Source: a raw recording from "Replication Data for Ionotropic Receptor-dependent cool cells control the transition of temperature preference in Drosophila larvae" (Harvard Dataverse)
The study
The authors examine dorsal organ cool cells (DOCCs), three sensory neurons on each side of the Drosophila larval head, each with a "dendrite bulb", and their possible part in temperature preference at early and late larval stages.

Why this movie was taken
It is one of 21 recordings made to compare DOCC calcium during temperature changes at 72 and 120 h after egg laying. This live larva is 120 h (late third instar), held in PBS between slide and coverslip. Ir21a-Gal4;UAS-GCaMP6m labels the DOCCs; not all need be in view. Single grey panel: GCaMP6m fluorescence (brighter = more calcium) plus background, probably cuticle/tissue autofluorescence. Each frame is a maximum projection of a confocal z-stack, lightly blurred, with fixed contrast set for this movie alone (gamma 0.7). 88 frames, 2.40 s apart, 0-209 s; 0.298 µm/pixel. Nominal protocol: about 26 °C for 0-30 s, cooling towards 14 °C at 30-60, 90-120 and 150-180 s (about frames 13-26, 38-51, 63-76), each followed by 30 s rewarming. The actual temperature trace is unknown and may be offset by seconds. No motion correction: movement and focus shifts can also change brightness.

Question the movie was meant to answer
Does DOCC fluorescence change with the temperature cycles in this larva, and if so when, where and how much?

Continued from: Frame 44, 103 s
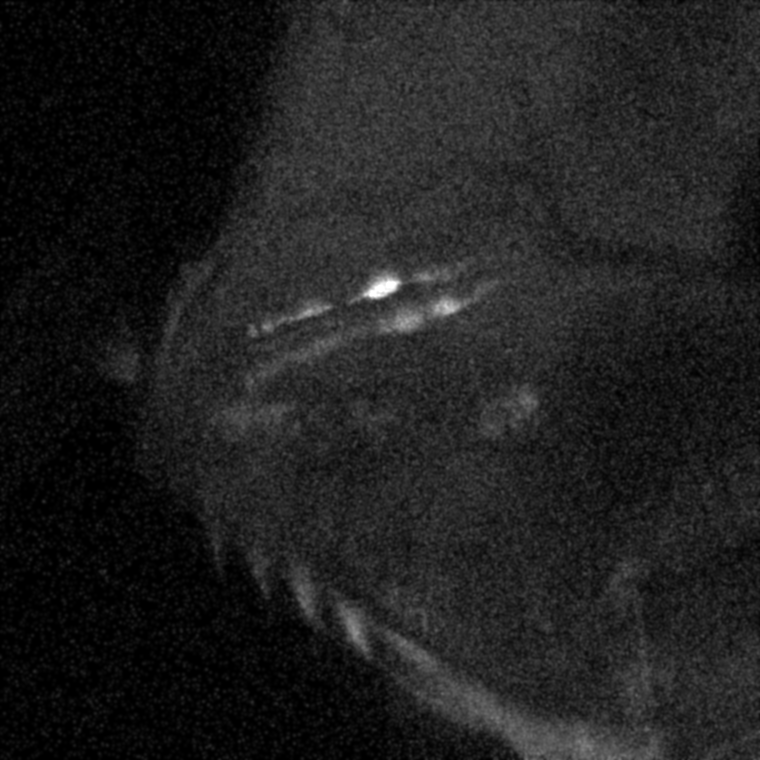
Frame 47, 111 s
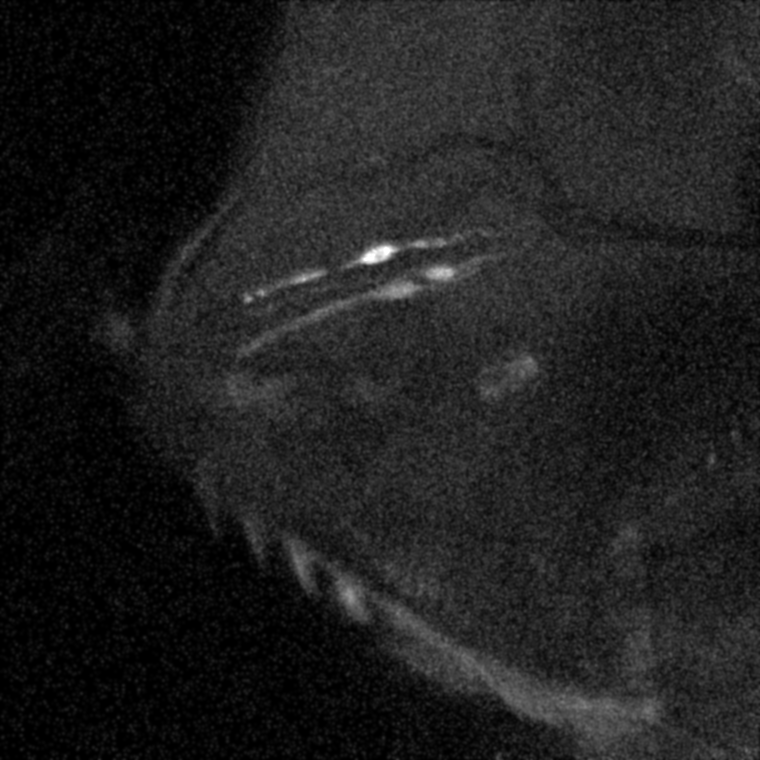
All three DOCCs hold their raised calcium through the middle of the second nominal cooling, as expected if Ir-dependent current continues while the head is still getting colder. The head shifts again between frames, but the somata, dendrites and axons stay bright in each pose from 106 to 111 s. There is no progressive rise or decay, so adaptation is not apparent over these few seconds, although saturation in the third soma could hide small changes there.

The dendrite nearest the lobes becomes a thin, continuous process again by 106 s, supporting defocus or movement, not calcium loss, as the cause of its broadening at 103 s. Its axon passes beside the middle soma, so the two cells' signals could mix there.

The gap in the third dendrite stays in the same place and is faintly bridged at 106 s. A very narrow stretch holding little GCaMP6m now seems more likely than movement between slices. The lobes sharpen slightly with focus but show no clear cooling response.

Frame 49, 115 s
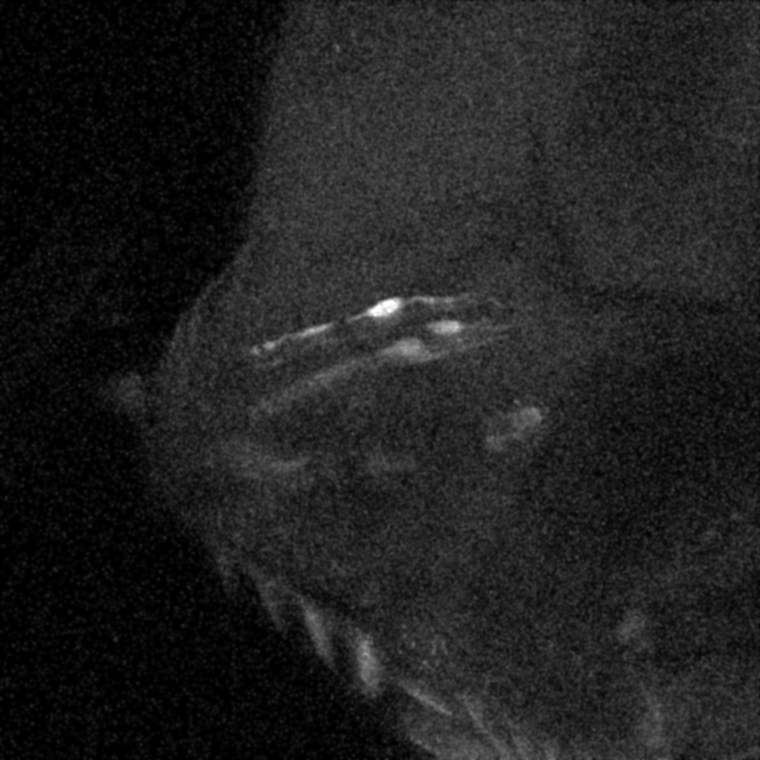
All three DOCCs still hold raised calcium late in the second nominal cooling, as expected if cold-driven current continues. At 113 s the head moves sharply, probably by muscle contraction, and the soma nearest the lobes appears to streak into a broad smear while its dendrite almost vanishes. By 115 s both are visible again in a new head pose, so this was not a brief loss of calcium.

The third cell stays fairly sharp at 113 s while its neighbour smears. This suggests that the two lie at different depths and were scanned at different moments of the movement, which supports focus as the cause of their earlier opposite changes. The dendrite nearest the lobes remains broader and dimmer than at 111 s, probably for the same reason. A faint short process beside the third cell's tip may be the middle cell's ending.

The gap in the third dendrite persists through the movement, again favouring a narrow stretch. The lobes show no clear cooling response.

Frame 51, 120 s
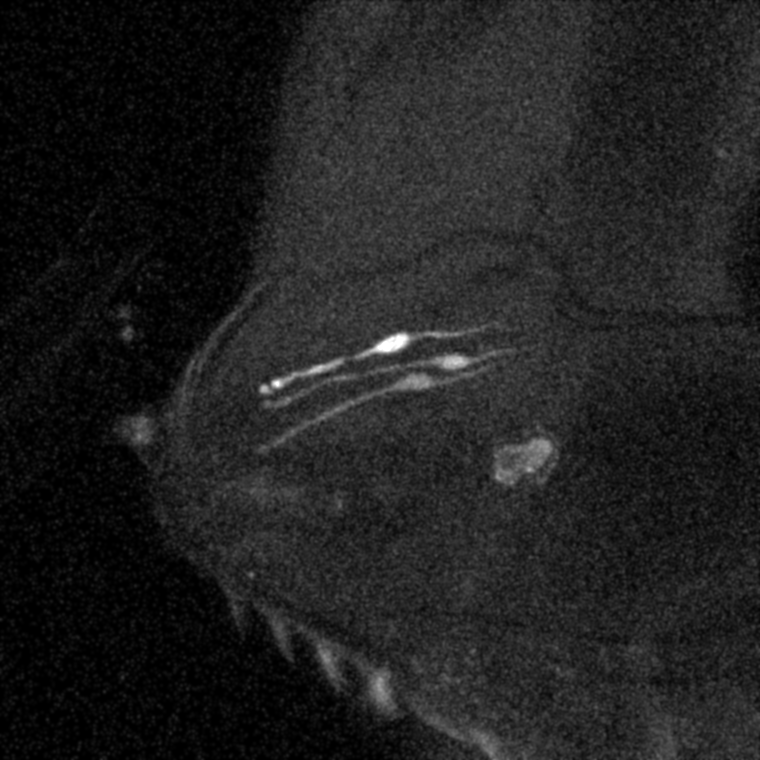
All three DOCCs still carry raised calcium at the nominal end of the second cooling, so the cold-driven response has not visibly collapsed or adapted. Thermal lag and slow calcium clearance could keep it high beyond the protocol switch.

As the head settles into a new pose at 120 s, the dendrite nearest the lobes narrows from a diffuse band into a thin process, and the middle cell's dendrite becomes traceable from soma to tip. The lobes and head cuticle sharpen too, so better focus explains this more simply than new calcium entry. The faint process seen at 115 s is now confirmed as the middle cell's ending, lying close beside the third cell's two puncta. The remaining dendrite ends apart from them, with no distinct bulb visible.

The third dendrite's gap is wide at 118 s but nearly closes at 120 s, so I correct my earlier emphasis: it probably combines a narrow stretch with changing focus.

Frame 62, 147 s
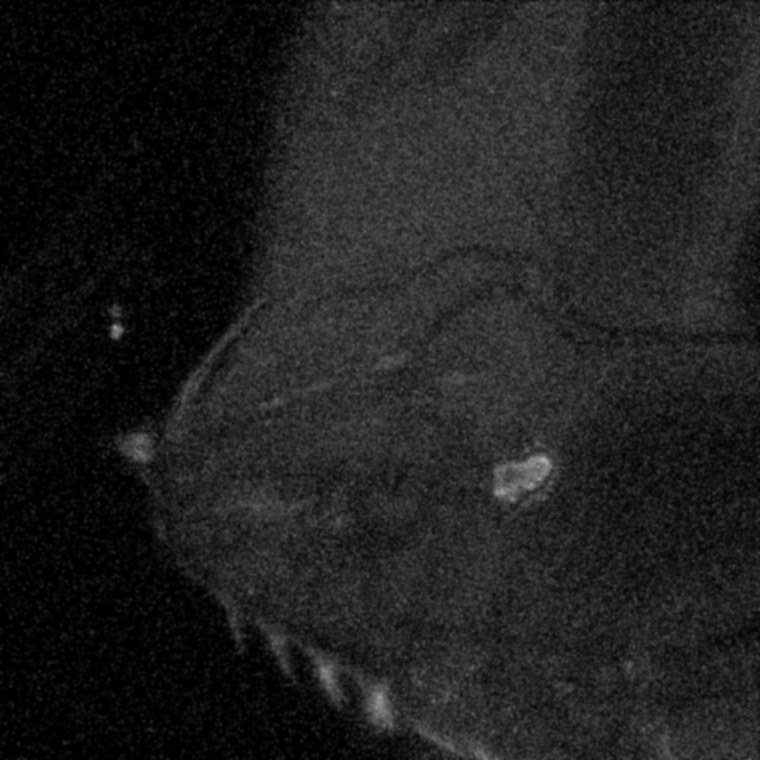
All three DOCCs lose their raised calcium again during the second nominal rewarming, so the neurons have now switched on and off in step with two temperature cycles. The lag repeats too: at 125 s the third cell is barely changed and the middle cell slightly dimmer, but the neuron nearest the lobes has already lost a third or more of its signal. By 130 s the axons have vanished and the third soma is out of saturation, followed by a slower decline almost to background by 147 s. The head drifts only slightly and the lobes stay sharp and nearly as bright, so this is calcium loss rather than defocus. It also makes the lobes unlikely to be cool-sensing cells.

As at 72–77 s, the third cell's dendrite and tip puncta outlast its soma, outshining it at 130–135 s, and the middle cell's ending also lingers as its soma fades. Residual Ir current near the sensory ending could explain this: voltage-gated entry in the soma would probably stop earlier as the cell repolarises. Slower dendritic clearance is an alternative. The neuron nearest the lobes again falls first relative to its own starting signal, so its early loss is not just a matter of being dimmest.

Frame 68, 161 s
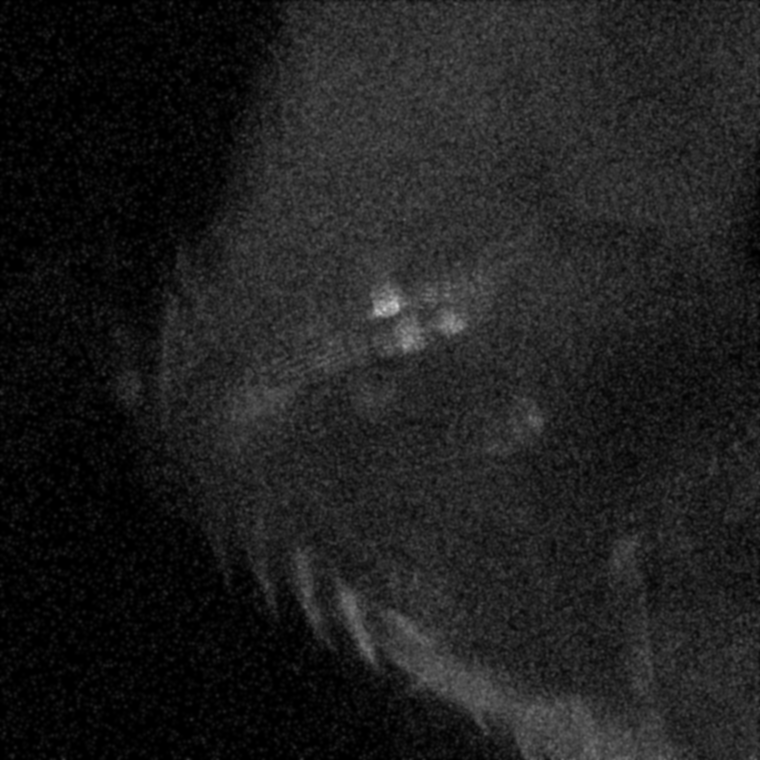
The DOCCs switch on for a third time, about 9 s after nominal cooling begins, consistent with cold again reaching the Ir receptors. Until 156 s they are almost invisible; by 159 s two slender somata with their processes stand out, one dendrite running well forward. The head barely moves between those frames and the lobes do not sharpen, making this a clean onset and favouring rapid calcium entry over refocusing.

The lit pair are the two neighbours, while at the third cell's position only its axon glows faintly, with no clear soma rise. It has now come on after its neighbours, and axon before soma, in all three cycles. That fits a B-type cell, which needs cooler temperatures than its A-type neighbours (PMC11459462). The lobes fade from 149 s, so cooling also shifts the focal plane; this could dim the third soma here, but could not explain the first cycle, when it stayed in view unchanged as its neighbours rose.

At 161 s a large head movement leaves three compact bright spots whose spacing matches the three somata, so the third cell has probably joined within one frame. Response size is unreadable here.

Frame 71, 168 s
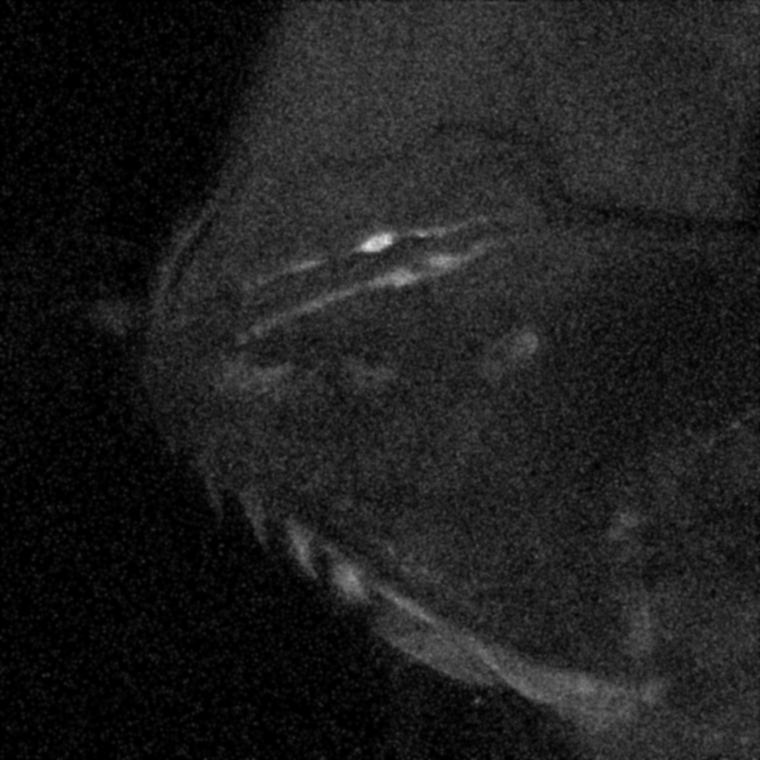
All three DOCCs now carry raised calcium midway through the third nominal cooling, so the cool-evoked response has returned in every cycle without obvious failure. Continued cold-driven Ir current probably sustains it. By 166 s the head gives a sharp view: the third cell again has the brightest soma, and signal extends along its axon, dendritic swelling and tip, while its neighbours' somata lie close together.

Their arrangement matches the three spots at 161 s, so those were probably the three somata. That puts the third cell's appearance within one frame of its neighbours', so the delay in this cycle was at most about one frame, shorter than in the first. Movement and the order of scanning through the stack could account for a lag that short, so this cycle alone would not show a delay. The extra faint soma-like patch at 163 s disappears once the head steadies, as expected of a motion duplicate.

At 168 s the dendrite nearest the lobes broadens and the third dendrite's gap widens as the head shifts, while the somata stay bright, favouring changed focus over adaptation. The lobes remain dim.

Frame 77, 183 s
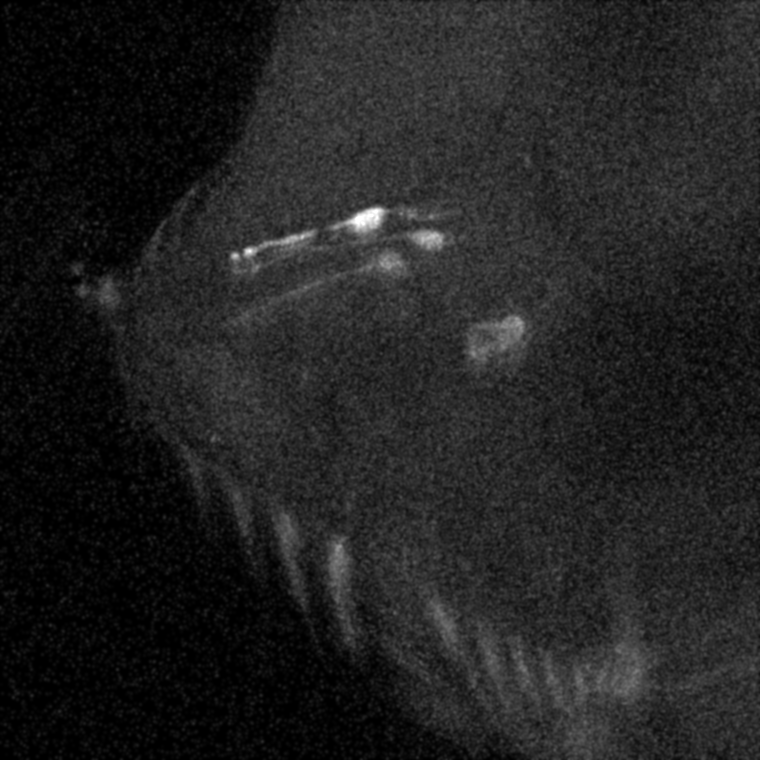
All three DOCCs keep raised calcium to the nominal end of the third cooling, so the cold-driven response has lasted through each step without obvious fatigue. The head jerks at 171 s, smearing the soma nearest the lobes across several positions, but the same three cells reappear by 173 s and stay bright once it steadies.

From 178 s the third cell's dendrite and two tip puncta sharpen, and by 183 s they are very bright, with the middle cell's ending visible beside them. The lobes and head-tip spots sharpen too, so refocusing probably explains much of this; extra calcium entry at the ending is not excluded. In the new pose at 183 s, the dendrite nearest the lobes turns faint and diffuse, as in earlier head shifts, so early shut-off is not shown.

The lobes have now sharpened near the end of every cooling step, supporting a focal drift tied to temperature, though movement contributes. If so, cooling brightness may be underestimated.

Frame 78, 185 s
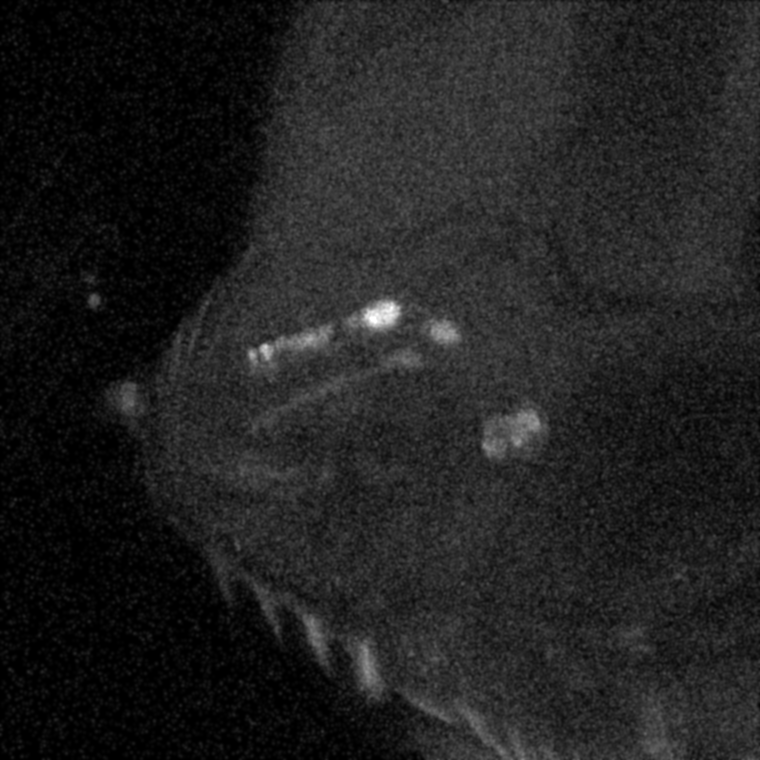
The third switch-off appears to have begun, about 5 s after nominal rewarming starts, although all three DOCCs still carry raised calcium. The neuron nearest the lobes has lost about half of its summed soma signal since 183 s, the middle cell slightly less than a fifth, and the axons have almost vanished, while the third soma stays near the display limit. The same order marked the start of the two earlier falls, at 65–67 s and 125 s, and fits warming closing the Ir-dependent channels with the cells switching off in sequence.

A large head shift, probably a muscle contraction, broadens the third cell's dendrite and tip puncta sideways, as smearing during the z-stack would. Smearing alone should spread the signal rather than remove it, and the lobes do not dim, so blur is unlikely to explain the loss fully; a change of depth for that one soma cannot be excluded. The lobes now look split into more compartments, which may be motion duplicates rather than extra cells. A further fall in a steadier head would settle it.

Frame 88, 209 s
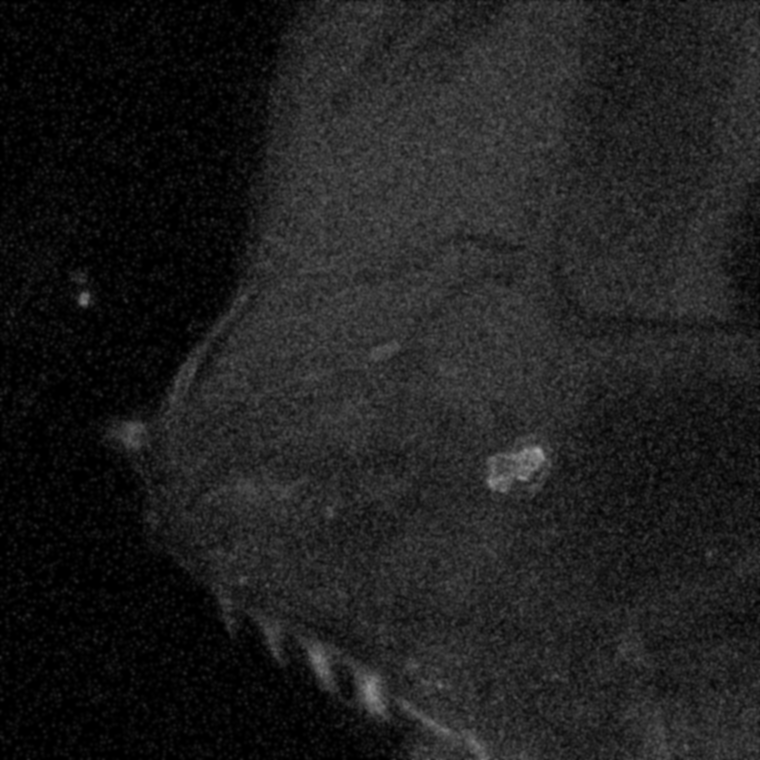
All three DOCCs switch off for the third time during nominal rewarming, as expected if warming closes the Ir-dependent channels and calcium is cleared. Most of the loss occurs between 185 and 190 s, partly hidden by movement; from 190 s the head is nearly still and the cells fade gradually. The lobes sharpen as the DOCCs dim, then nearly hold their brightness, so defocus cannot explain the fall. Their extra compartments at 185 s were motion duplicates.

At 190 s the third cell's dendrite and tip puncta again outshine its soma, making this a repeatable feature of the switch-off and favouring lingering entry or slower clearance near the ending. By 209 s only a faint third soma remains, perhaps resting GCaMP6m in the cell's largest volume. The neuron nearest the lobes again fades first, and both neighbours end far below their brightness at the start.

This larva's DOCCs therefore responded reversibly to all three coolings, from soma to dendrite and axon. Saturation, movement and focus limit comparison of response sizes. The third cell came on last every time; the still-headed first onset makes a true delay likely, and with its forward soma and short dendrite it is probably the B-type DOCC.

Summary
DOCCs are bipolar thermosensory neurons. From other work, cooling opens cation channels that need Ir21a, Ir25a and Ir93a in the dendrite; depolarisation raises calcium, while warming silences the cells. In this larva, three DOCCs on one side showed low GCaMP6m signal at nominal 26 °C (0–24 s). They brightened in each cooling step: one soma by 31 s, its neighbour by 34 s and the third from 36 s; then two by 96 s and the third by 98 s; then two at 159 s and probably all three at 161 s. Soma, dendrite and axon stayed bright to the end of each step, with no clear adaptation. On rewarming, the fall began about 5 s past the nominal switch, was steep by 72, 130 and 190 s, and continued until 89, 147 and 209 s, probably as channels closed and calcium was cleared. Repeated recovery argues against bleaching as the main cause. Head movements changed focus, but the first two falls occurred in a nearly still head.

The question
Yes: DOCC fluorescence rises with each nominal cooling and falls with each rewarming. The movie answers whether and roughly when clearly, where mostly, and how much only partly. The best evidence is the falls at frames 28–37 and 53–61, when the lobed structure held its brightness, and two onsets in a still head: the third cell at frames 15–16 and its neighbours at frames 66–67. All three somata, dendrites and axons responded; the bulbs were not securely identified. In the first cooling the two neighbours rose roughly 2.5- to 3-fold over rest and the third soma at least eightfold, to the display limit. Focus shifts and saturation prevent firm comparison between cycles or cells.

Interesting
1. Calcium is not uniform along the third cell. At every onset its axon lit before its soma; at every switch-off its dendrite and tip puncta outlasted the soma (72–82, 130–135, 190 s). Thin processes fill faster, and receptor current or slow clearance may linger at the ending, but scan order could mimic the axon's lead. Fairly sure both repeat, unsure why. Test: fast unsaturated single-plane imaging and voltage imaging.

2. The three DOCCs are not equivalent. The third cell came on last in every cycle, by about 5 s in the first, while the neuron nearest the lobes switched off first even relative to its own signal. The third cell has the foremost soma and shortest dendrite, so it is probably the B-type DOCC, which responds from about 26 °C on cooling, against 32 °C for the two A types (PMC11459462). Likely, not proven. Test: measured slow ramps with a calcium-insensitive red marker.

3. The two neighbours were visible at 0–24 s but fell to less than a fifth of that, near background, after each rewarming, with the lobes similarly bright and sharp. Warming probably suppresses tonic calcium below rest. Moderate confidence, because the real temperatures are unknown and the cells' own depth may have changed. Test: ratio imaging through warming steps from steady temperature, in controls and Ir21a mutants.

